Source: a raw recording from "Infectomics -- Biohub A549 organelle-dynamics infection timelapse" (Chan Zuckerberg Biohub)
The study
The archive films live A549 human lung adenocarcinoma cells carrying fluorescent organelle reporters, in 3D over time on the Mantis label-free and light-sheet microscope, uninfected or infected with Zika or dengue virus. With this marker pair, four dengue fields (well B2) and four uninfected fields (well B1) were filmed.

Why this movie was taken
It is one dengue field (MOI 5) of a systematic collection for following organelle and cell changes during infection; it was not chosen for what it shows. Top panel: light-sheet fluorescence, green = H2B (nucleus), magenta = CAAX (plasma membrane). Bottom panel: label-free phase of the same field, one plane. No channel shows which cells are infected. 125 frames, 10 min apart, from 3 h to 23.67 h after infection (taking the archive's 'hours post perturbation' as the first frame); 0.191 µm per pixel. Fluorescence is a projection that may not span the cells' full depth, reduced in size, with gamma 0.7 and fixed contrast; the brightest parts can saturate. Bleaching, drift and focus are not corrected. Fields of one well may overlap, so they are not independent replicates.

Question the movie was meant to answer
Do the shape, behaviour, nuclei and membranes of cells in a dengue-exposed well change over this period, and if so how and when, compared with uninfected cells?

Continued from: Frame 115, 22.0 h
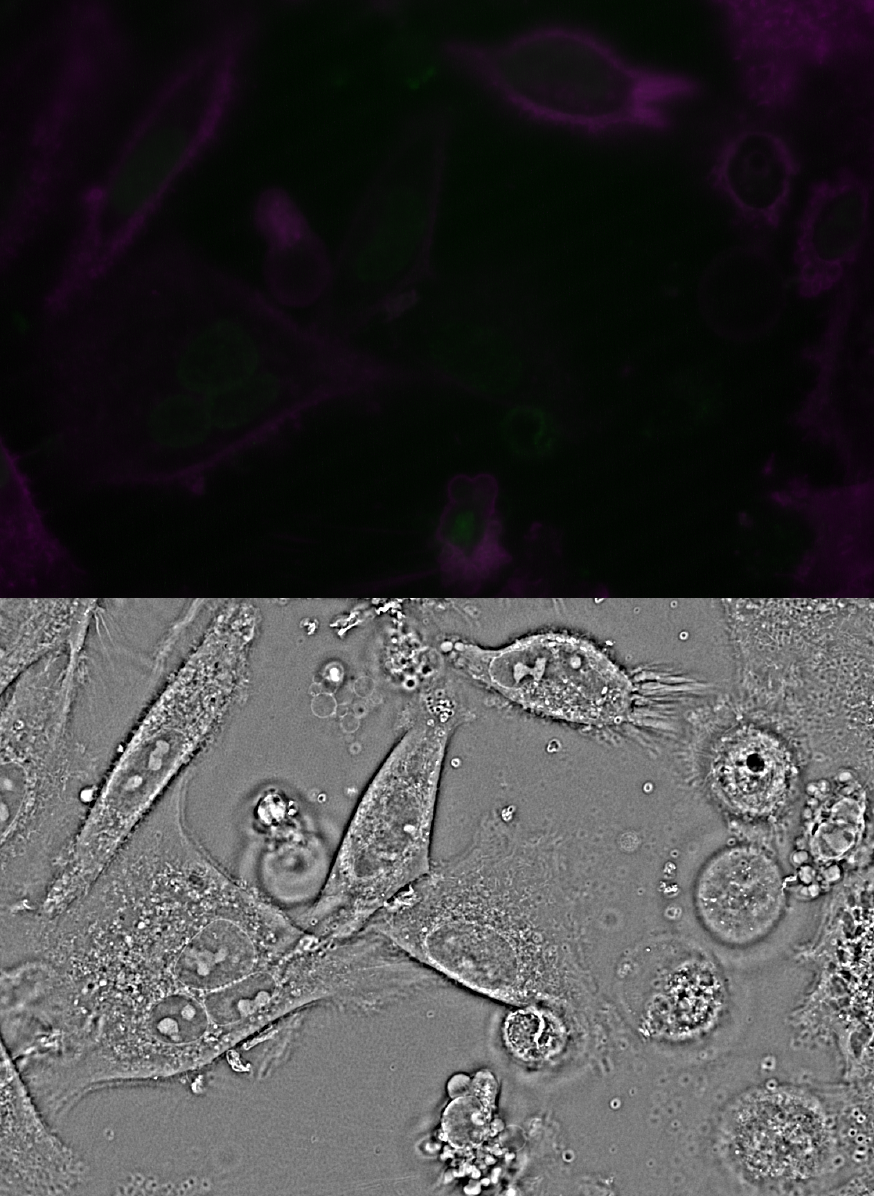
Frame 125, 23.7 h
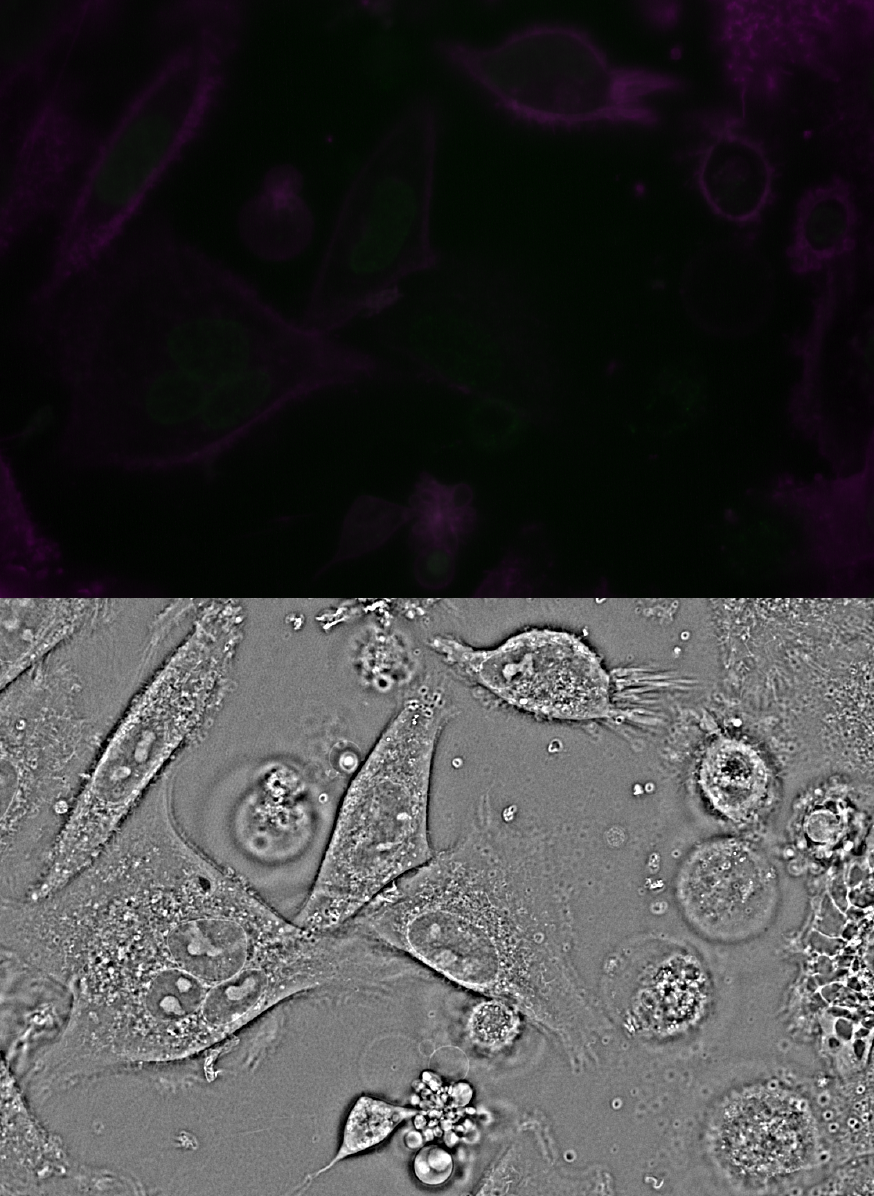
The bottom cell has moved from collapse to fragmentation, with its chromatin packed into one body. Its compact H2B lay in a separate rounded lobe at 22.2 h and was out of view when the focus shifted at 22.3 h, by which time the heap was a rosette of rounded lobes. From about 23.2 h a compact H2B spot, brighter than living nuclei, lies in a round, phase-bright lobe at the rosette's edge. This fits apoptotic blebbing with condensed chromatin retained in an apoptotic body rather than dispersed. Between 23.3 and 23.7 h a smooth lobe beside the rosette became a teardrop with thin, tethered tails, probably a large fragment pulled out along remaining adhesions.

The former triangular cell's dense clump tumbled around its balloon, which swelled again by 23.2 h, so this corpse is loosely attached and probably still taking in water. The far-right cell's cytoplasm became a coarser, lacy network of holes, suggesting vacuolation or a retracting, perforated lamella, and its neighbour above became a compact ball.

The multinucleate, elongated and central cells end spread, with intact nuclei and nucleoli. Injury is patchy to the end, as it is in uninfected fields, where rounded, blebbed and spread cells also lie side by side. What stands out in the dengue fields is the larger share of refractile, fragmented rosettes, a possible viral contribution that needs replicate wells and an infection marker.

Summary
The A549 cells hold a sheet together by balancing adhesion and actin-driven spreading against actomyosin contraction. From 3 to about 5 h, spreading kept pace: lamellae ruffled, cells overlapped, and one inlet of the gap nearly closed. By 6.8 h the triangular cell had contracted and was ringed with blebs. By 8.8 h several gap-side cells were shrinking, and by 11.3 h the sheet was losing ground; bare substrate rose from about 5% of the field at 8.8 h to 28% at 23.7 h. From about 12 h single cells collapsed asynchronously, some slowly, others from spread or teardrop-shaped to a blebbing ball within ten minutes. Apparent lysis followed from about 17 to 18 h, suggesting apoptosis with secondary necrosis, or primary lytic death. The triangular cell blebbed for roughly 14 h before failing at about 21.5 h, and the bottom cell stayed spread until 21.8 h, then collapsed by 22.0 h. At 23.7 h the multinucleate, elongated and central cells remained spread with intact nuclei and nucleoli, among corpses and bare substrate. Survival therefore differed strongly between neighbours.

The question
Shape, behaviour and membranes clearly change: the 3.0 and 3.8 h frames show a spread, exploratory sheet, 6.8 h the first sustained blebbing, 14.0 h widespread retraction, and 23.7 h lysed remnants beside survivors. Nuclear change is less certain. Most nuclei stay whole until their cell collapses, and H2B compacts in a few dying cells. Most of this is not specific to dengue. Three uninfected fields filmed the same way show blebbing from 5.8 h, retreat by about 10 h and rounded, dying cells by the end, and both markers fade alike (H2B to at most about 6% and CAAX to about 18% of the start by 8.8 h). Light damage is a likely shared cause, though the movies do not test it. What may differ is how cells die late. Sudden, lasting exposures of substrate within ten minutes numbered 5, 4 and 11 in three dengue fields against 2, 1 and 0 in three uninfected ones, and refractile, fragmented corpses covered more area at the end in the dengue fields. With one well per condition, possibly overlapping fields and no infection marker, this is a hint rather than proof of a viral effect.

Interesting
1. No cell visibly divided in about 21 h, although A549 cells usually double in roughly a day. One uninfected field had two divisions between 3 and about 4.5 h, but I found none later in three uninfected fields sampled every 50 min. Division may therefore have stopped in both wells. In other work, high near-UV doses cut mitoses by 80% and left rounded, arrested cells [PMC12738901]. I am moderately confident in the absence, not the cause. Repeat at lower light doses with a cell-cycle reporter.

2. Late collapse looks more abrupt in the dengue fields: cells that were spread become refractile, bead-like rosettes within ten to thirty minutes, whereas uninfected cells mostly round slowly and stay in one piece. Infection may add a switch-like death on top of a shared stress. Confidence is low to moderate because each condition is one well. Test replicate wells, unlit controls, caspase and membrane-permeability reporters, and viral-antigen staining.

3. One cell blebbed for about 14 h with an intact nucleus before ballooning, whereas others collapsed within an hour or so. An uninfected cell also blebbed from 5.8 h for many hours, so this contractile stress state needs no virus and may be separable from death. I am confident of the sequence, not of its mechanism. Test ROCK and caspase inhibitors at several light doses.

